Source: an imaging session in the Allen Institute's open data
# VIP cells in one patch of visual cortex share a favourite picture and answer it in the gaps

VIP interneurons are usually described as following the animal's state and distinguishing poorly between images. In this small patch of primary visual cortex the image mattered a good deal. The mouse watched eight thoroughly familiar photographs. One of them held the VIP population at nearly three times the level of the others, and 19 of the 24 cells preferred that same picture. The cells did most of this firing while the screen was blank between flashes.

The task also showed only a fraction of what the cells could do. When the flashes stopped, their activity almost tripled for five minutes. When a film began, they reached their highest level of the session. Thirty seconds later the same film played again and drew about a fifth as much.

## The circuit and the experiment

VIP cells are inhibitory neurons named for the vasoactive intestinal peptide they make. Other work shows that they inhibit somatostatin interneurons, which in turn inhibit both pyramidal cells and the VIP cells themselves. Active VIP cells can therefore release pyramidal cells from inhibition. Running recruits them, although the consequences depend on the stimulus (Neuron 2018, PMC5946730). They favour weak stimuli and are often suppressed by high contrast (eLife 2020, PMC7591255). In the task used here, novel pictures excite them, whereas familiar pictures suppress them and leave them ramping up between flashes (Garrett and colleagues, eLife 2020, PMC7043888).

This session followed 24 VIP cells in layer 2/3, 175 µm deep, in a field of about 350 by 400 µm. At least two look more like processes than cell bodies. The mouse was a five-month-old female, head-fixed on a running disc, who had seen these pictures in 18 earlier sessions. For an hour, a picture flashed for 0.25 s every 0.75 s, repeating until it changed to another. Licking after a change earned water. On 150 occasions a flash was left out. Five minutes of grey screen came before and after the task, and ten passes of a 30-second film ended the session.

The mouse worked and then gave up. For the first 34 minutes she mostly stood or shuffled, and caught 44 of 61 changes. Part of this was guessing by the clock, since she licked about every four seconds whether or not the picture changed. In the last 17 minutes she ran at an average of 18 cm/s and caught 2 of 90.

Activity below is the percentage rise of a calcium indicator's fluorescence above its resting level (ΔF/F), averaged over cells unless stated. The task average was 9%. Differences are given in percentage points. Neural and stimulus times agreed to within one imaging frame, 32 ms.

## One picture lifts most of the population

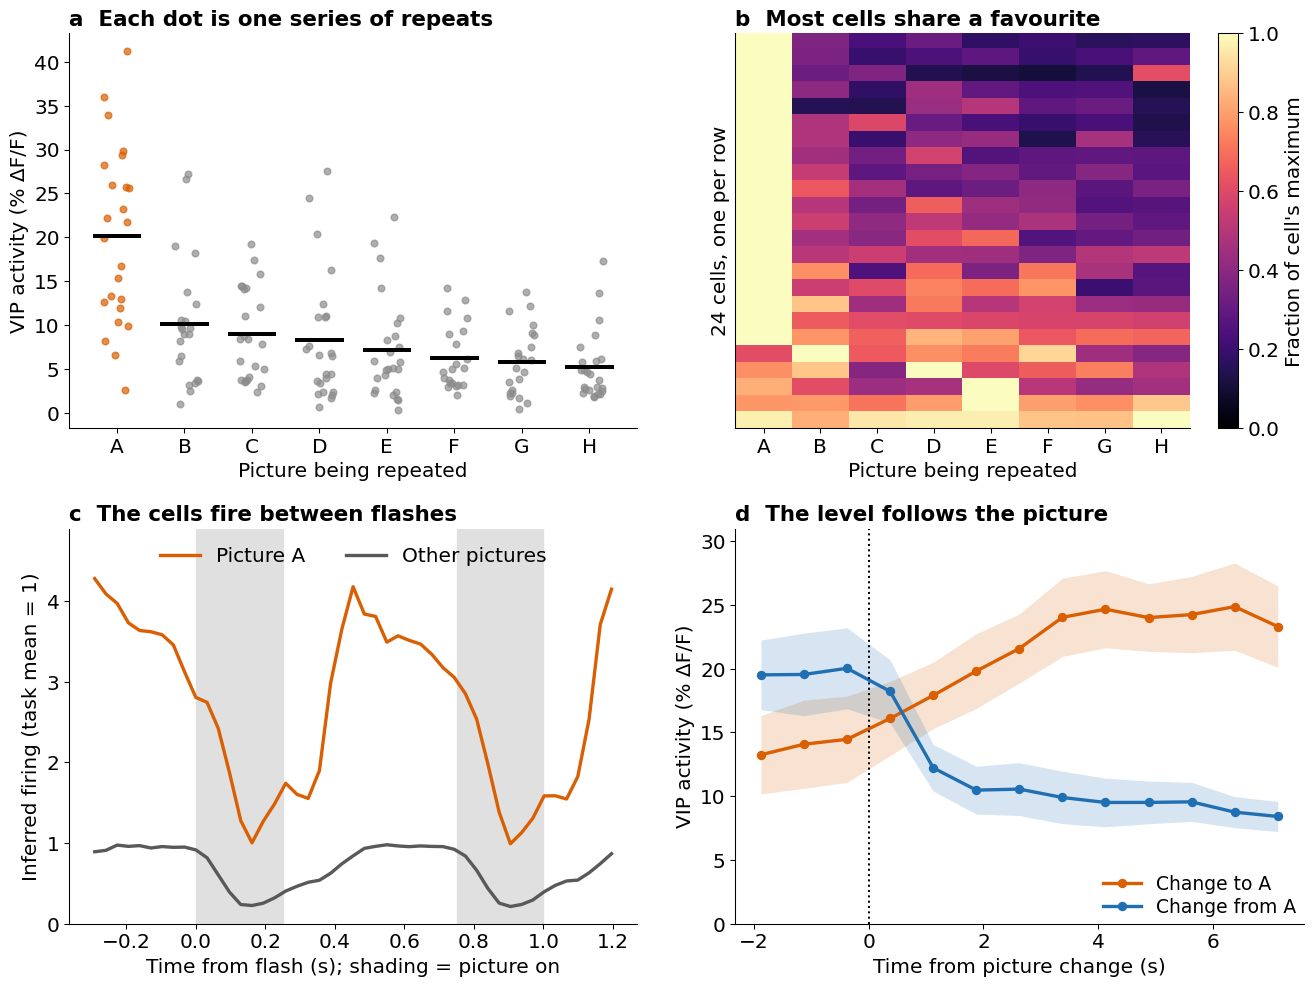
Call the favoured picture A. While it was repeating, the population averaged 20%, against 5 to 10% for each of the other seven (panel a). Picture identity mattered to 22 of the 24 cells after allowing for running, pupil size, gaze, licking, brain motion and time in the session. Nineteen were most active with A (panel b). Cells that fluctuate together will often share a favourite by accident, but shuffled pictures gave this much agreement only 2% of the time. One very active cell supplied a third of the population signal. Without it the contrast remained, at 13.6% against 5.5%.

Even A suppressed the population when it appeared (panel c). Across pictures, firing inferred from the calcium signal fell within about 0.1 s of each flash, to a third of its rate in the gap. After A disappeared, firing rebounded sharply within about 0.2 s. The sag that follows belongs to the very active cell, which supplied 60% of inferred firing; the rest held their rate until the next flash. After the other pictures, firing recovered to a plateau about a quarter as high. When the display switched to A, fluorescence built up over four or five flashes, perhaps partly because calcium accumulates. When it switched away, most of the excess was gone by the second flash (panel d).

The cells thus carried a trace of the picture through the blank. Fluorescence late in a single gap identified which of the eight was repeating 34% of the time in held-out series, where chance is 12.5%. Some of this is lingering calcium: inferred firing, which misses weak activity, gave 18%. Running, pupil, licking and gaze together managed 12%.

The mouse gave no sign that A was special. She caught 7 of 22 changes to it and 46 of 158 changes to the rest, and neither her speed nor her pupil differed reliably between pictures. A led when she was still (12% against 2 to 6%) and when she ran (27% against 6 to 16%). The agreement among cells was weaker early on, however: 13 preferred A in the first 34 minutes and 19 afterwards.

The likeliest explanation is local. These cells all serve roughly the same part of the visual field. A may put something there that recruits little somatostatin inhibition, or that strongly excites neighbouring cells when it vanishes. Another patch of cortex would then favour another picture. This is a guess, since neither the pictures' content nor the receptive fields could be examined.

## A film recruits nearly every cell, then loses its hold

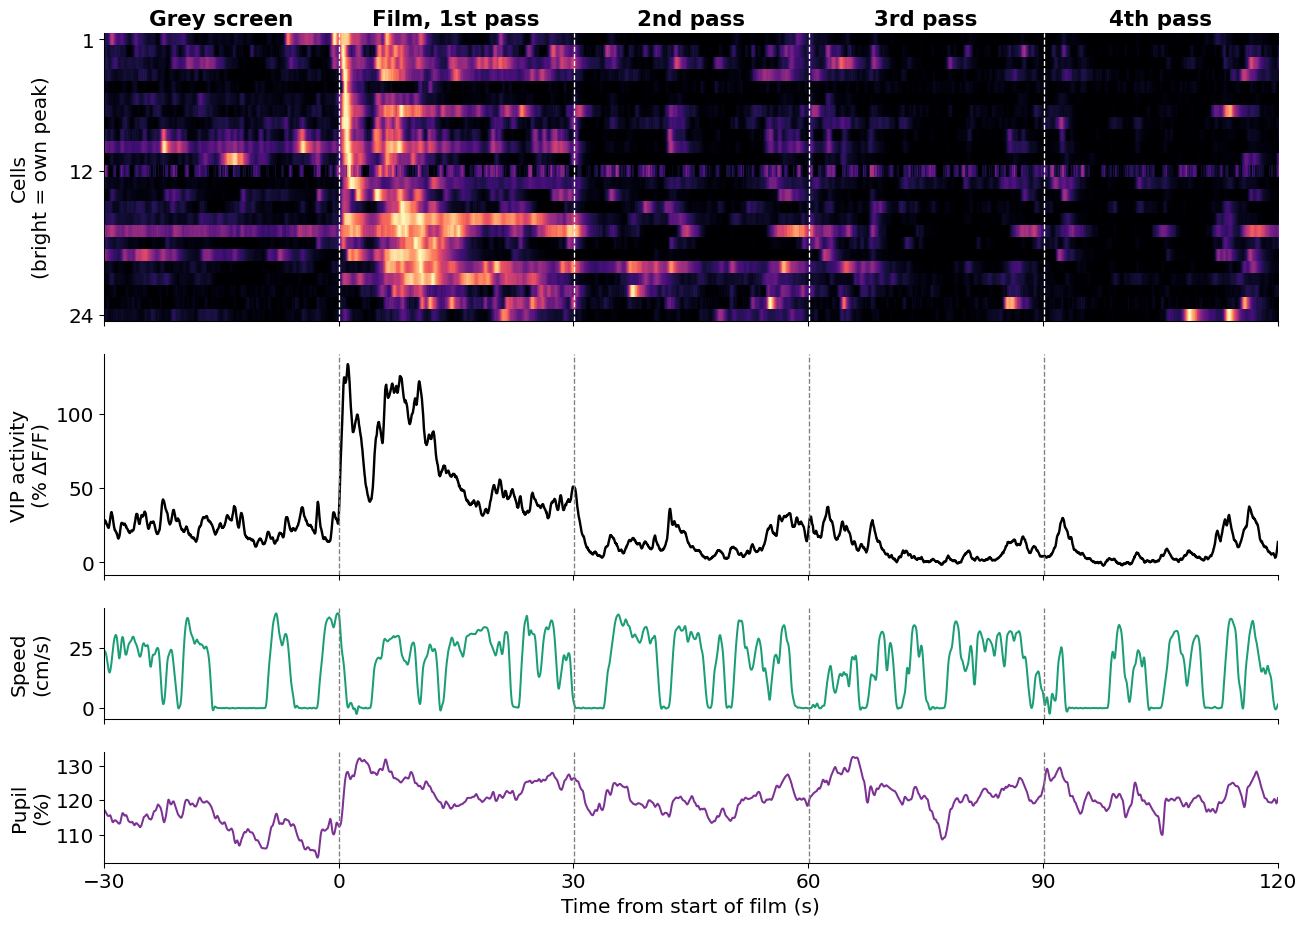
The population began rising within about 0.1 s of the film's start and averaged 65% over the first pass. The most active half-minute of the whole task had reached 44%. On the second pass the same frames drew 14%, and the remaining passes drew 5 to 19%, less than the preceding grey screen. All 24 cells were less active on the second pass than on the first, and 22 were more active on the first than on any other.

Running and pupil-linked arousal do not account for a fall of this size. The mouse averaged 20 cm/s on the first pass and 18 cm/s on the second. Between the fifth and tenth seconds she ran faster on the second pass, yet activity was 12% where it had been 108%. Her pupil widened when the film began and stayed wide. It was widest on the tenth pass, when the cells averaged only 14%.

It is tempting to say that the circuit recognised the film after one viewing, but several things argue for caution. Activity was already fading within the first pass, from 95% in the first ten seconds to 41% in the last ten. The further drop as the film looped coincided with the mouse stopping. She had probably seen the film on earlier days. A brief burst on the ninth pass reached three quarters of the original peak. And when the film ended and the screen apparently darkened, the cells surged again, averaging 60% over the remaining 18 s of recording.

The safer reading is that the cells answered an abrupt change of visual context and adapted over tens of seconds. That resembles their known response to novel pictures, on a much shorter timescale. A transient neuromodulatory or feedback input, or inhibition that builds with exposure, could produce it. There was only one first pass, so this is a single event seen in many cells.

## Missing flashes release the cells by very uneven amounts

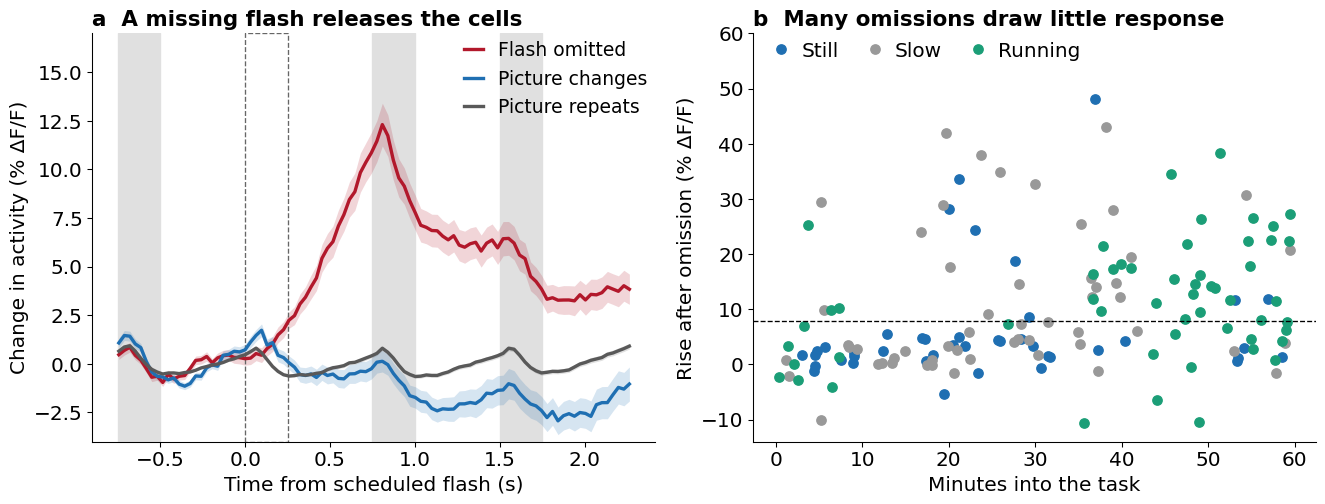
The standard result for familiar pictures held. When a flash was omitted, 21 of 24 cells rose significantly, and the population gained 9.6 points on average. Activity left its usual course about 0.2 s after the flash was due and climbed until the next picture cut it off, peaking at 0.8 s (panel a). The rise was similar on omissions without eye movements and on those without licks.

That smooth average hides a wide range of sizes (panel b). Activity rose on 85% of omissions, but only 42% cleared the dashed line, which one ordinary flash in twenty exceeds. The strongest fifth of omissions supplied 60% of the summed response. Running made the response larger without making it more dependable. The median rise was about 3 points at rest and 12 during running, but background fluctuations grew too. Against ordinary flashes in the same state, about half of omissions stood out in either case. The cells responded more in the last 17 minutes, after the mouse had abandoned the task, than in the first 34 (11.8 against 6.9 points). Running, pupil size and elapsed time rose together and cannot be cleanly separated. The response evidently did not need the mouse to be working for water.

The events that mattered to the mouse did little. A change of picture significantly excited just one cell. Reward gave no population burst: activity was 7.9% before rewarded changes and 5.4% one to three seconds after, an unreliable difference, with two cells rising and one falling. Reward does activate most VIP cells across cortex during early learning of another task (eLife 2022, PMC9683790). Long training may explain the contrast.

Spike recordings in this task suggest that omission responses in visual cortex are an uninterrupted ramp following the previous picture, with no special signal at the missing one (Science Advances 2025, PMC12094227). Here the cells departed from their usual course about when a flash would have suppressed them, which fits simple release. Against that, fluorescence climbed about seven times faster during an omission than in an ordinary gap. Mutual inhibition could cause such acceleration, as VIP cells gain the upper hand over somatostatin cells. So could the indicator, which exaggerates bursts. Neither requires the cells to predict anything.

## The end of the task leaves the cells active for minutes

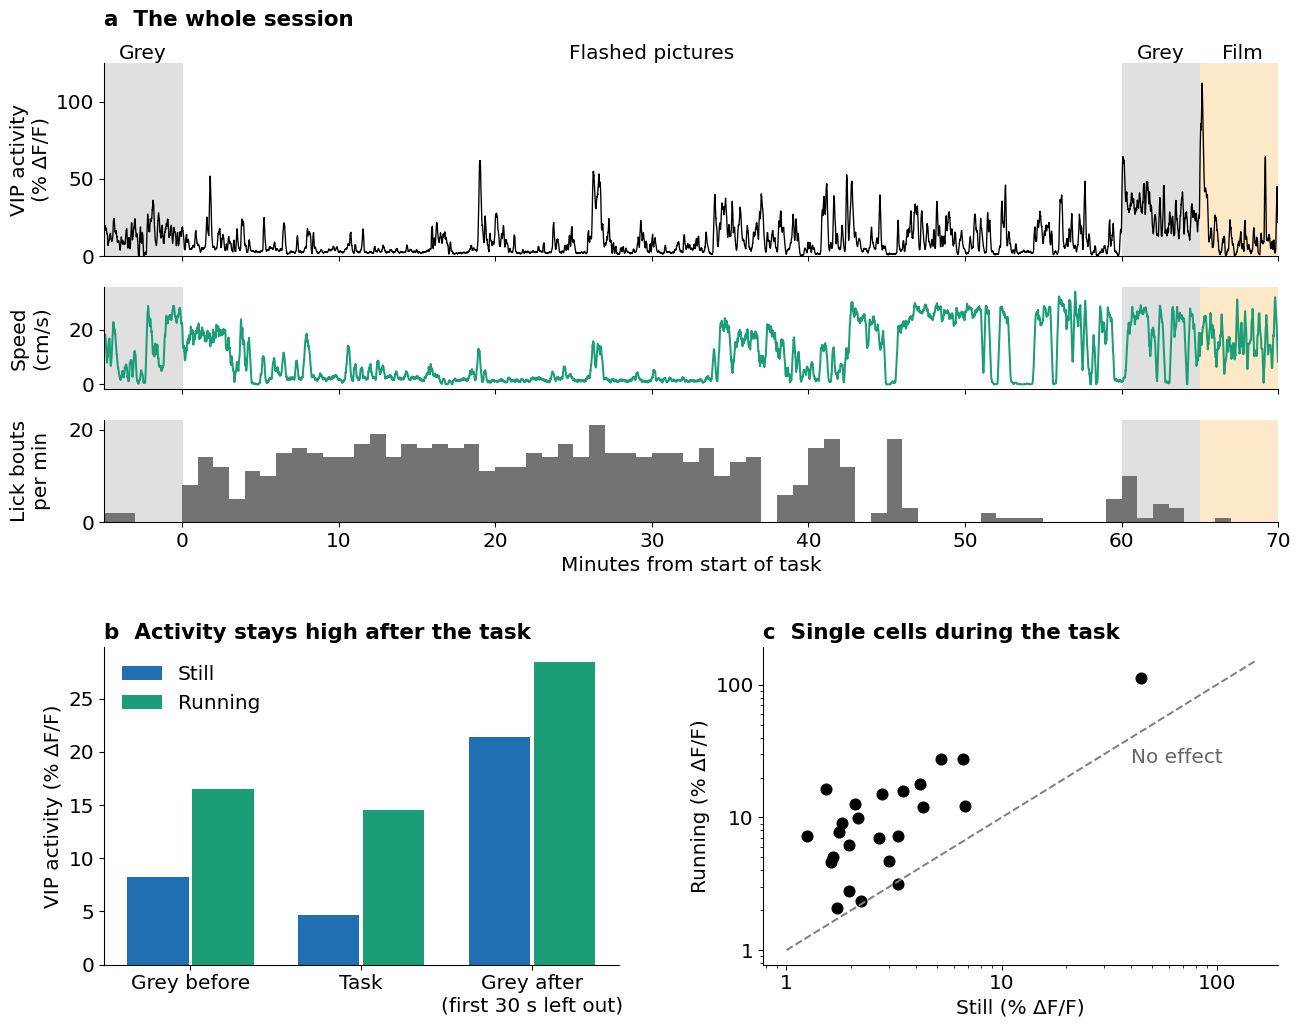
The end of the task was in effect an omission that never finished. With no picture to interrupt them, the cells kept climbing and reached 90% about 3.4 s after the last flash, while the mouse stood nearly still. An ordinary omission, which peaks at about 21%, may therefore reveal only the start of a much larger release. This happened only once, however, after picture A and just as the mouse had resumed licking and earned two rewards.

Activity then stayed high (panel a). It averaged 28.5% over the five grey minutes, against 10.4% over the last five minutes of the task, and 23 of 24 cells were higher. Running speed was the same in the two periods, about 18 cm/s, and pupil diameter differed by about 1%. In the fifth minute the population was still at 23%. Resting fluorescence in the typical cell changed by only 3 to 4% over the session, so drift is an unlikely cause.

The identical grey screen before the task had produced only 14%. Comparing running with running, and setting aside the first 30 s of the rebound, the cells averaged 28% after the task and 16% before it (panel b). The pupil was about a fifth wider afterwards, so arousal could explain this before-and-after difference. It does not explain the step at the end of the task.

The stream of familiar pictures probably holds these cells down, most plausibly through somatostatin cells. An hour of that might also leave the inhibition weakened, or the VIP cells more excitable, for minutes afterwards.

## Running raises activity without dictating it

During the task, running significantly raised 22 of 24 cells and lowered none (panel c above). The median cell was 3.1 times as active above 10 cm/s as at rest, with a range from no change to roughly tenfold. The population rose from 4.6% to 14.5%, and further speed added little.

Running did not guarantee activity. In a quarter of the seconds spent above 20 cm/s, the population stayed within its usual resting range. Running, pupil and licking together predicted 18% of the flash-to-flash variation in held-out stretches. Picture identity alone predicted 11%, and all of these together with omissions predicted 33%. Sideways brain motion predicted none.

Nor was the sign of the effect fixed. One bright cell rose from 3.5% to 16% with running during the task. On the grey screen afterwards it reversed, averaging 109% during the mouse's brief rests and 35% during running.

High VIP activity did not signal readiness to perform. While the mouse was still licking, the population stood at 14% before missed changes and 8% before detected ones. Most of that association disappeared after allowing for running, pupil, time and the preceding picture.

Running probably supplies a broad excitatory drive, for which acetylcholine is the usual candidate, while visual input determines how much of that drive becomes firing. In keeping with this, picture identity was easier to read from the cells during running (43% correct) than at rest (24%).

## Eye movements in one direction excite the cells

The mouse made frequent rapid horizontal eye movements, or saccades. Across the task and grey periods, 312 saccades in one direction raised the population by 2.8 points within about half a second. Thirteen cells rose significantly and one fell. Saccades in the other direction were followed by a fall of about 1 point. That fall need not be suppression, because it only undid a rise in the second before the eye moved. On the plain grey screen the contrast was sharper, at about plus 4 and minus 3 points.

The exciting saccades tended to accompany braking, and the others accompanied acceleration. The contrast nevertheless survived when speed was steady (plus 2.2 and minus 1.7), and braking without a saccade did not raise activity. During the film both directions raised activity, perhaps because any shift of a textured scene stimulates the retina.

Visual cortex is known to receive a direction-specific, non-visual saccade signal from the pulvinar nucleus of the thalamus (Nature 2022, PMC9534749). A large survey found about 21% of layer 2/3 VIP cells responsive to saccades, by its own criteria (eNeuro 2023, PMC10506534). Pulvinar input is a plausible source here. A grey screen still has edges that move across the retina, however, so a visual cause remains possible.

## A shared signal, and three cells outside it

During the task the cells rose and fell together, with a mean pairwise correlation of 0.33. Pictures and measured behaviour explained little of this, leaving 0.26. Distance hardly mattered: pairs closer than 100 µm averaged 0.38 and pairs more than 300 µm apart averaged 0.33, a difference within chance. This suggests a common input wider than the field. Quick changes from one flash to the next showed a slight local bias, 0.17 against 0.13. That leaves out the two apparent processes, which followed a neighbouring cell closely (overall correlations of 0.86 and 0.71) and may belong to it.

Three nearly silent cells barely joined in, correlating with the others at only 0.06 to 0.11. One responded to nothing in the task, whether flash, picture identity, change or omission, and gave two detectable calcium events in the hour. It gave eleven in the first pass of the film. Another reached three times its task maximum during that pass. The third fired at nearly the same moment, about 25 s into the film, on six of ten passes. Their quietness in the task probably reflects a high threshold or a narrow preference that eight pictures never met. Cells silent for the entire session would probably have gone undetected.

## What this suggests about the circuit

In this one patch of one mouse, familiar pictures kept VIP cells well below their capacity, and the level in the gaps depended on the picture. Running raised that level. Removing the pictures released the cells, and a new kind of scene briefly drove them hardest of all. If these cells disinhibit their neighbours as other work indicates, that disinhibition would depend on what this part of the visual field had just contained as well as on the animal's state. No somatostatin or pyramidal cells were recorded, so that last step remains an inference.

